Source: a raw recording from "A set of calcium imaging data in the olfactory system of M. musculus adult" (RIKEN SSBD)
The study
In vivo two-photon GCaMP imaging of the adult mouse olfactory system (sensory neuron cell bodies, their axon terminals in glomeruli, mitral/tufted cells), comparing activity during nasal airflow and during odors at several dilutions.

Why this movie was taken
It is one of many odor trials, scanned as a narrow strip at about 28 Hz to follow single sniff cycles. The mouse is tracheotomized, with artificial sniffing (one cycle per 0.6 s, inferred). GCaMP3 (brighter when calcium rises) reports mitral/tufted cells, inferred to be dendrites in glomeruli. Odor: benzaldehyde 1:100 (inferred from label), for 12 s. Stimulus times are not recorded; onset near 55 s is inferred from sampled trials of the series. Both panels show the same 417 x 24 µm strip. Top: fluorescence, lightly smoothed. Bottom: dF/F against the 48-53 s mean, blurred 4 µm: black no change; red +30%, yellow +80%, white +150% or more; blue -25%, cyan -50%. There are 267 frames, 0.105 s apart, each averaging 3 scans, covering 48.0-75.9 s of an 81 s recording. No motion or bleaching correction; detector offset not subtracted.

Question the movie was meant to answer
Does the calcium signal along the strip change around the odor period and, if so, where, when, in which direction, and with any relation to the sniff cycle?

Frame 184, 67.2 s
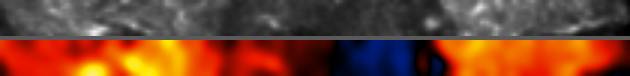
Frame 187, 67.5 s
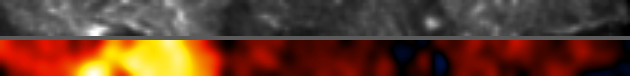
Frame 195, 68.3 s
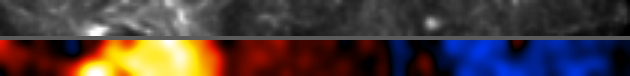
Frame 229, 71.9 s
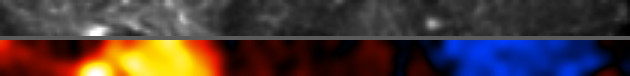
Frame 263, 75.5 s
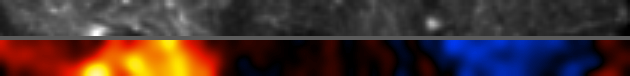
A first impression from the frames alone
The late glomerulus takes up extra calcium when the odor apparently ends, then stays excited for more than 8 s. Seen: the tufts sit at about 55-75% late in the odor. They rise to 105-114% at 67.5-68.3 s, in the same few tenths of a second in which both early territories collapse, and are still about 53% up at 75.9 s. Established: GCaMP3 signal falls when calcium entry stops, so the rise needs new entry and the slow loss is too long for indicator decay alone. Inference: odor-driven inhibition from strongly excited glomeruli capped this glomerulus and lifted at offset, while lingering benzaldehyde at a sensitive receptor, or recurrent excitation, kept supplying drive. A true OFF response of the sensory axons, or a brief odor concentration change at valve closure, remains possible. The same stimulus would thus leave opposite aftermaths in neighbouring output channels.

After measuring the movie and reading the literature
One odor channel surges when the smell ends
In four of four trials from one field of view in a mouse olfactory bulb, one output channel jumps up just as its neighbours switch off at the apparent end of a smell, and is still active eight seconds later; why it does so was not tested.

The tests that would settle the cause cannot be run here: no valve or sniff trace, no sensory-axon imaging, no block of inhibition. One test of mechanism that could be run came out against a simple release model. What stands is the observation.

Mitral and tufted cells sharing a glomerulus form one output channel of the bulb. In this strip two early glomeruli respond quickly to odor and collapse at its apparent end. A third, at about 60-145 µm, climbs over 2-4 s, then jumps as they collapse. In the main movie it goes from 1.10 to 1.75 dF/F while the early ones fall from 0.64 to 0.21 and from 0.87 to below baseline. The step appears in 4 of 4 trials, +0.50 to +0.67, against fake-offset maxima of at most +0.12. It starts within one frame of the distant glomerulus's fall and declines with a constant of 11-14 s. Motion, saturation, repeated frames and frame averaging do not produce it. It is one glomerulus, one odor, presumably one mouse.

Sniff phase also changes. In clean air this glomerulus moves with an early one; during odor it is opposite to the distant one (r -0.75 to -0.87); afterwards it realigns with one early glomerulus only weakly and with the other not at all.

Is this release from inhibition? For: the early glomeruli's fall coincides with the rise, a scaled sniff relation predicts 67-89% of its size, and a suppressed region recovers in 3 of 4 trials. Against: the prediction's bootstrap range includes the observed step in only 1 of 4; the other early glomerulus predicts a third; and a model with a suppression term, fitted before offset, predicted a fall in 4 of 4. That model ties slow drive to the early glomeruli, so an independent, lingering drive remains possible. Delay alone mimics the opposite sniff phase but also predicts a fall at offset in 4 of 4, so it cannot explain the surge by itself.

I put lifted suppression at any site at 50%, inside the bulb at 35%. Receptor antagonism and true OFF excitation remain open; published glutamate imaging finds suppression usually already in the input. The tail could be retained odor, a metabolite or self-sustained firing.

OFF responses and slow, outlasting responses are known. The nearest opened paper, PMC3578271, shows transient OFF responses in local neurons. The combination with changed sniff phase in an already excited glomerulus was not found, but the source paper could not be read and searches ran out. I call it a new case of a known kind.

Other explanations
1. Receptor-level antagonism or sensory-neuron block by benzaldehyde, lifting as it clears (about 25%, a subset overlapping 'release at any site' above). For: gives a surge with a long tail. Against: no early transient before block; S recovers in 3 of 4 trials. Not testable without axon imaging.
2. OFF excitation or rebound arising in sensory axons or in this glomerulus, without a suppression that was lifted (about 25%). For: suppression models underpredict the step. Against: gives no reason for the changed sniff phase. Not testable here.
3. Delayed drive alone, such as a metabolite or slow uptake (about 10% for the surge; likelier for the slow component). For: explains slow onset, tail and out-of-phase cycles (cycle r 0.69-0.79). Against: predicts a fall at offset in 4 of 4 trials.
4. Concentration puff or pressure step at valve closure (about 5%). For: M shows a tiny positive step in 2 of 4 trials (+0.02, +0.02, above fake maxima of -0.01 and -0.04). Against: M and E1 maxima at 67.3-68.5 s never exceed their earlier peaks. No valve trace.
5. Motion, focus, bleaching or display artefact (about 2%). Against: checks.

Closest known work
Nearest opened: PMC3578271 (passages). Juxtaglomerular neurons with OFF responses, proven by varying odor duration. Same: calcium rise tied to offset. Differs: local neurons, transient; here mitral/tufted signal (inferred), already excited during odor, lasting over 8 s, with one odor duration only.
PMC4219419 (passages): mitral cells occasionally show off-responses (citing Davison and Katz 2007, Kato et al. 2012), and slow rises and decays occur. Same kind; no sniff-phase account in the passages read.
PMC8059884 (passages): glutamate input to mitral/tufted dendrites can rise slowly and outlast odor; suppression is usually already in the input, against inhibition onto the cells. No offset surge in the passages read.
PMC13684750 (preprint, passages): metabolites give delayed, accumulating, out-of-phase responses. Explains sniff phase by delay; no offset surge in the passages read.
PMC6597857 (passages): inhalation-linked suppression exists, rare.
PMC7335155 (keyword check without match): abstract reports antagonism in sensory neurons.
PMC3610170 (passages): apparent offset responses from sniff bursts in awake mice.
Left as possibly new: surge plus persistence in one glomerulus that also changes sniff phase during odor.
From memory, unread: Patterson et al. 2013 (odor afterimage); Economo et al. 2016.

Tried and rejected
Raw-data handling: each frame averages 3 scans and 0.105 s frames give about 6 points per 0.6 s cycle, enough for a step lasting seconds but coarse for phase; the 48-53 s baseline is constant within a trial and cannot create a step; excerpting 48-75.9 s hides the end of the tail; undisclosed black level affects absolute size. My high-pass filter could distort phase near offset, so phase claims use windows away from it.
Rejected: display artefact (both panels agree); motion or focus; chance step; optical bleed from early glomeruli (would make L fall); delay alone.
Withdrawn from my first draft: full realignment of L after odor (not with E1); no change at all in M (tiny step in 2 of 4); the sniff cycle as strong evidence of suppression (delay mimics it).
Two searches refused, quota used.

